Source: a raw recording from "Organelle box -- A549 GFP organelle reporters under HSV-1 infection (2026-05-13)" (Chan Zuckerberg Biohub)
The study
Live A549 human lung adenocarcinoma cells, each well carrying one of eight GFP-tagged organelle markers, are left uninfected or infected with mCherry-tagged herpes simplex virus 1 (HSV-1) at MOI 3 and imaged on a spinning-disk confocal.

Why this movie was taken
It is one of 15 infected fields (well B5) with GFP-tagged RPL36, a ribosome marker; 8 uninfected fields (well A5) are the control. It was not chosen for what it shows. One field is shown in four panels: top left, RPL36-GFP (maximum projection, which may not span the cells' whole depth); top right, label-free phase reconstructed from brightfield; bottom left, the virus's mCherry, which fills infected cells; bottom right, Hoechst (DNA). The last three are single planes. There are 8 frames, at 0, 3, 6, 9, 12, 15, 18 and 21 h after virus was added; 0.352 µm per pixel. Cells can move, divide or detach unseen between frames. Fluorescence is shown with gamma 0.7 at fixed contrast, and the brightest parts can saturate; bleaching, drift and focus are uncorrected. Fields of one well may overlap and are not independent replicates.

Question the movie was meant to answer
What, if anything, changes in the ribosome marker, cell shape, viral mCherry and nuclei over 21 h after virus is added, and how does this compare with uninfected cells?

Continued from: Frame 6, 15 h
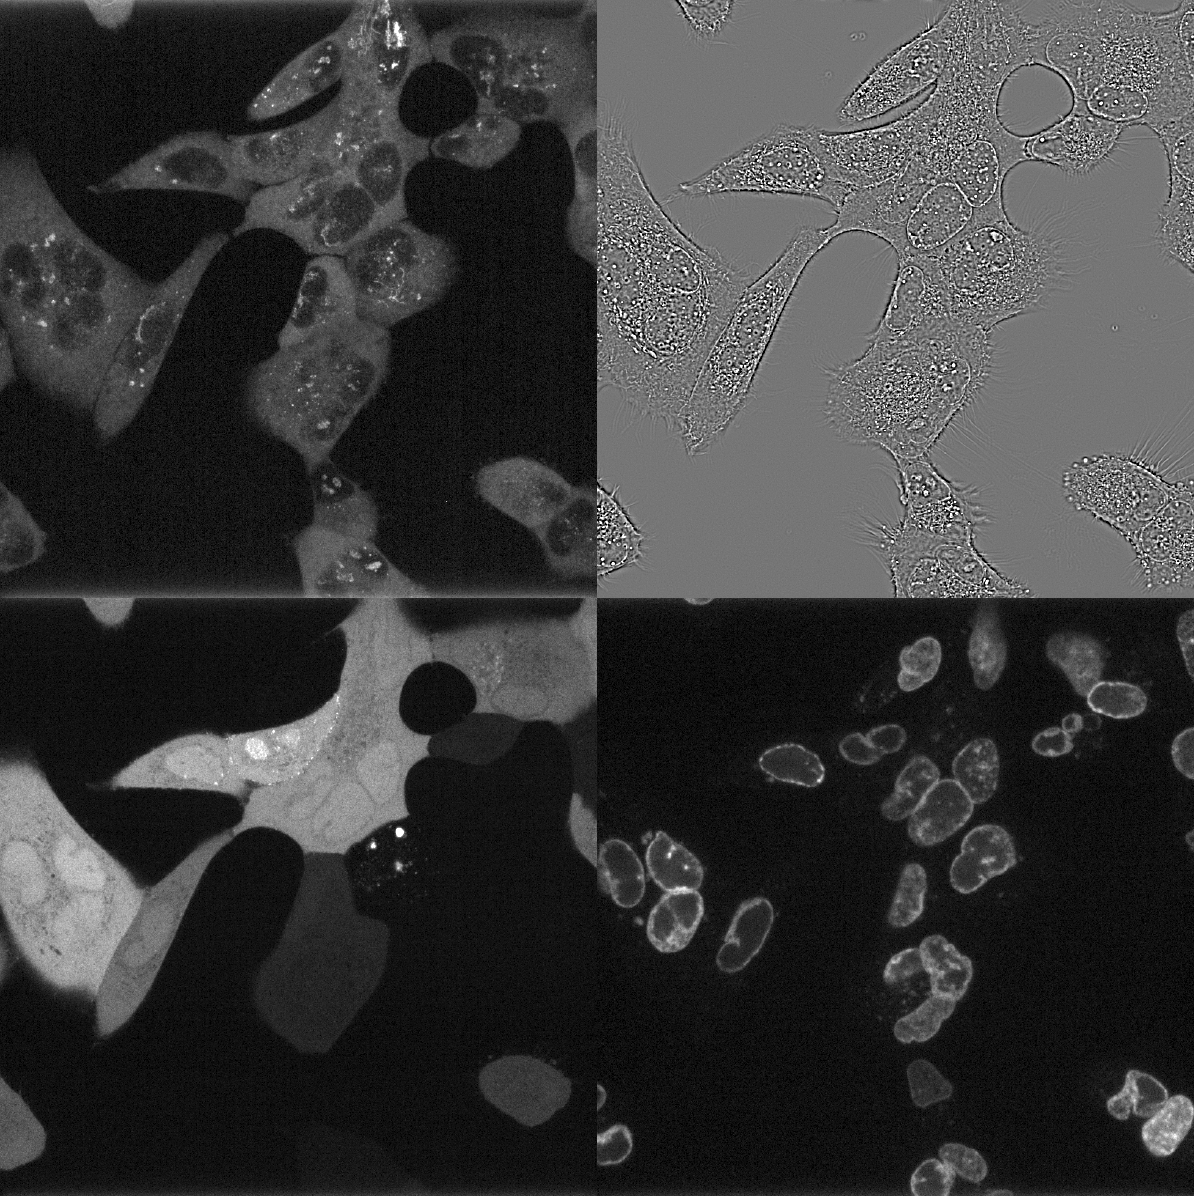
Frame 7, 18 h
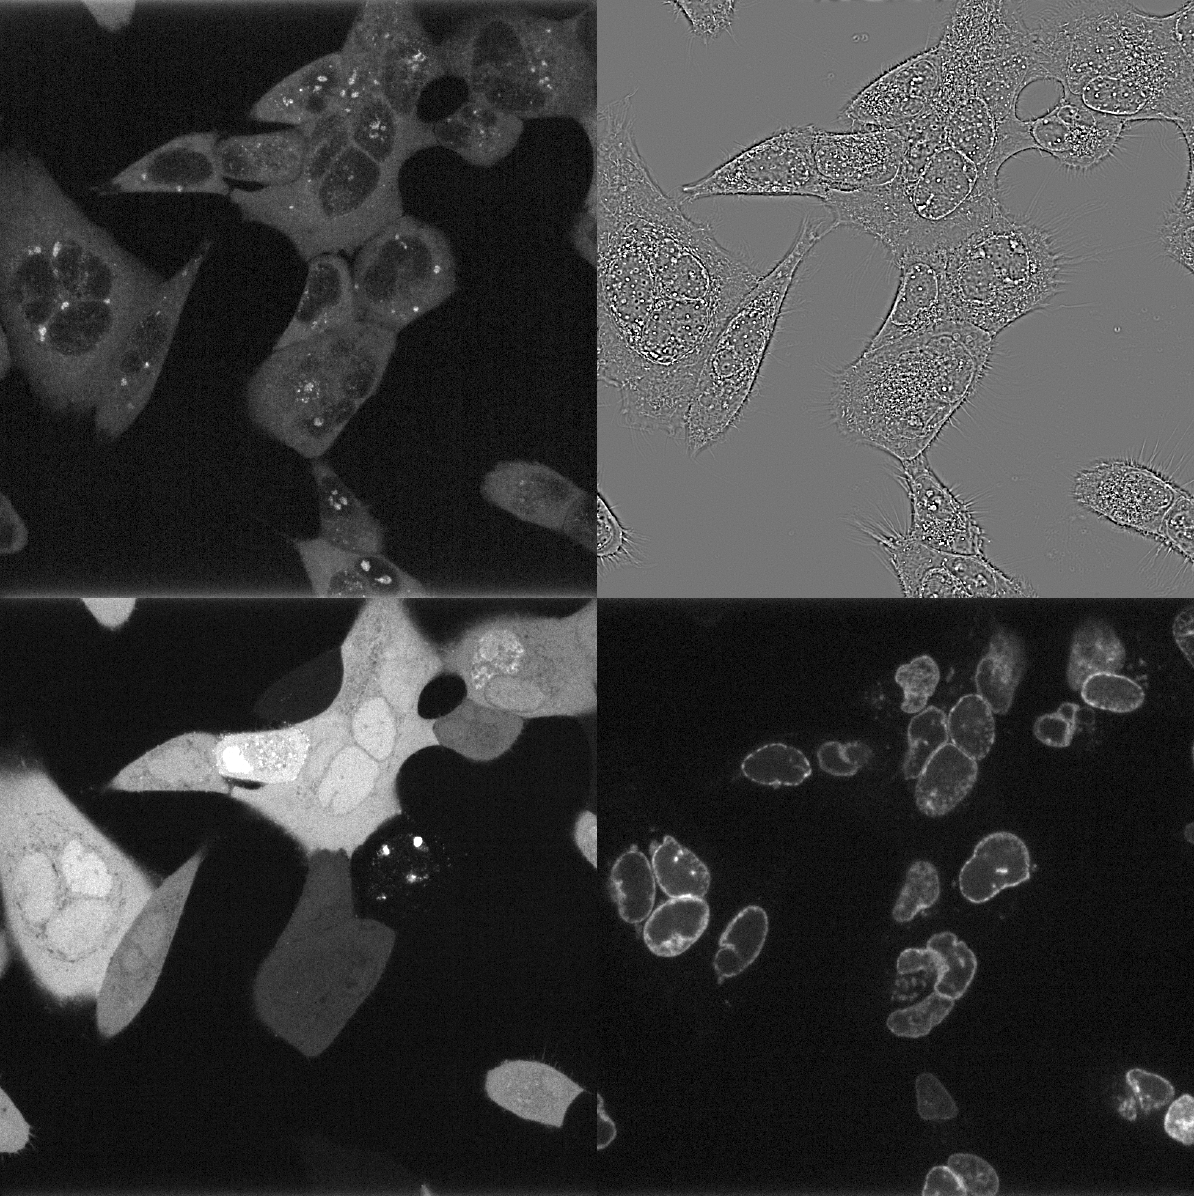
Infection is now reaching its late stage: the viral reporter keeps rising and nucleoli give way across most nuclei. In the central syncytium, mCherry remains brighter in the nuclei than in the cytoplasm, while RPL36-GFP has largely lost its nucleolar clumps, leaving dark interiors and scattered puncta. The left mass shows the same loss, with coarse puncta at nuclear margins. The cytoplasmic pool persists but looks dimmer; uninfected cells also dim over these hours, so bleaching could explain most of it.

The cell beside the pointed one has contracted into a compact block, opening a gap from the syncytium. Its mCherry is saturated beside granular signal and its nucleus is shrunken, suggesting late cytopathic collapse. The elongated cell has also withdrawn its tip from the centre.

The cell with bright nuclear foci still lacks diffuse reporter, yet its chromatin is now a clear rim and its nucleolus is gone, so weak mCherry does not mean weak infection. The upper-left cell has gained faint mCherry but keeps a sharp border against the syncytium, so it has probably not fused. The bottom cell has very little mCherry and keeps bright nucleolar clumps in one nucleus while the other's chromatin is marginated. The small cell just above it has no detectable mCherry, even chromatin and compact, round nucleoli, making it the field's best internal comparison.

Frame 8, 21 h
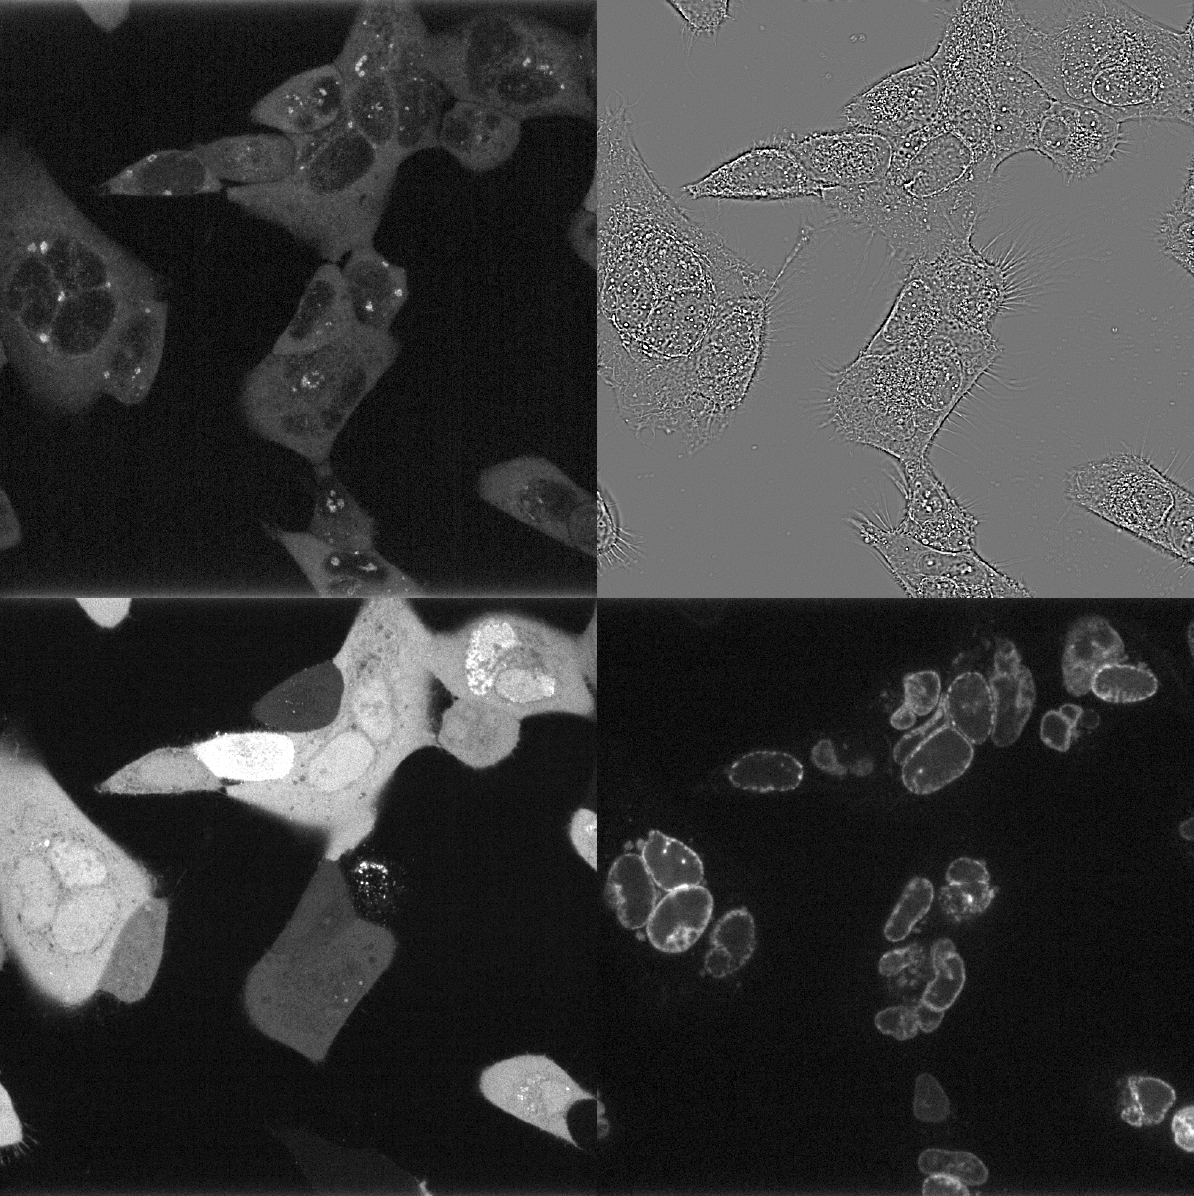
Infection is now mainly dismantling cell architecture, with cells yielding at different rates. The cell with bright nuclear foci has shrunk, its large rimmed nucleus has become a small lobed, clumped one, and its foci have broken into many finer puncta. It still lacks diffuse mCherry, so it may be dying without ever filling with reporter. The elongated cell has rounded against the left mass, trailing a long retraction fibre, yet its distinct mCherry level argues against fusion.

The cell beside the pointed one is now mCherry-saturated throughout with faint, broken Hoechst, but it remains attached. In the upper-right mass, coarse mCherry granules cover and flank one nucleus, perhaps viral assemblies or reporter aggregates. The central syncytium has small mCherry-excluding spots, possibly vacuoles.

Most marginated nuclei lack nucleolar RPL36-GFP, while the cytoplasmic pool persists. The upper-left cell, now moderately mCherry-positive, and the bottom cell, still faint, keep nucleolar clumps; the small cell above the bottom one stays reporter-negative with compact nucleoli and even chromatin. Uninfected fields at 21 h are nearly confluent, with compact nucleoli, few rimmed nuclei and no mCherry, so nucleolar loss, margination and retraction go with infection rather than with 21 h of imaging.

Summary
RPL36-GFP follows large-subunit assembly: the protein concentrates in nucleoli, then joins the cytoplasmic ribosome pool. At 0 h these A549 cells have compact nucleoli, mostly smooth nuclei and broad attachments. By 6 h many nucleoli are jagged or broken into clumps and some cells are retracting, with no clear mCherry.

Viral mCherry and a rim of displaced Hoechst are evident in a few cells at 9 h and spread by 12 h. HSV-1 replication compartments are known to displace chromatin this way and enlarge nuclei [PMC5378911]. A left-edge mass shares one mCherry level by 9 h and a central one by 12 h, which suggests fusion, probably driven by viral glycoproteins.

From 15 to 21 h mCherry rises, and most marginated nuclei lose their nucleolar clumps while RPL36-GFP puncta remain. The cytoplasmic pool persists, though dimmer. Ribosome assembly sites thus appear to be disrupted before the pool is lost, although the movie does not measure synthesis or translation. Other work finds that HSV-1 separates ribosome biogenesis factors from rRNA and depletes ribosomal subunits [PMC12204162]. By 21 h some cells have contracted, while one small cell without mCherry keeps compact nucleoli and even chromatin.

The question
Infected and uninfected fields differ clearly. In this field, the typical largest nucleolar clump per nucleus shrinks from about 18 µm² (0 h) to 14 (6 h), 8 (12 h) and 4 (21 h); two other infected fields end near 5, while three uninfected fields stay at about 12 to 22. The 6 h difference is modest in size and clearer in shape. Nuclei with a brighter Hoechst rim than centre rise from none to about 90% here (55 to 82% in the other two), against 6 to 11% in controls.

Cells cover about 67% of this field at 0 h, 75% at 3 h and 53% at 21 h; uninfected sheets go from about 70% to 98% and gain nuclei. mCherry is absent at 0 h, detectable at 9 h and strong but uneven at 21 h, and never appears in controls. Cytoplasmic RPL36-GFP falls by about 36% here (39 to 41% in the other infected fields) but also by 16 to 29% in two controls and 35% in the third, so most of it is probably bleaching, and a true loss of ribosomes is unproven.

The fields come from one infected and one control well and may overlap, so they are not independent replicates.

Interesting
1. Nucleoli reorganise by 6 h, before clear mCherry, and uninfected cells imaged alike do not follow. Early viral activity might alter rRNA transcription or processing; a response to the inoculum is the main alternative. I am confident of the change, less so of its cause. Pulse-label rRNA and stain for ICP4, with inactivated virus and with acyclovir to separate entry effects and effects needing viral DNA replication.

2. One cell beside the central syncytium carries mCherry foci inside its nucleus from 12 h without diffuse signal, yet its chromatin clears and its nucleolus disappears before its nucleus shrinks. Infection may be stalled or express the reporter poorly; alternatively, the foci are aggregates. Confidence is moderate that reporter level misses its stage. Stain for ICP8 and capsid protein, and use electron microscopy.

3. Some cells touching syncytia, including the pointed and upper-left ones, keep sharp mCherry borders to 21 h, and in the lower column a RPL36-GFP edge persists where mCherry shows no step. Cells may resist fusion, perhaps through differences in receptors or viral glycoprotein, or join through openings that pass mCherry faster than ribosomes. The borders are clear, the reasons guesses. Photoactivate a cytoplasmic tracer, stain nectin-1 and gB, and block gD or gB.

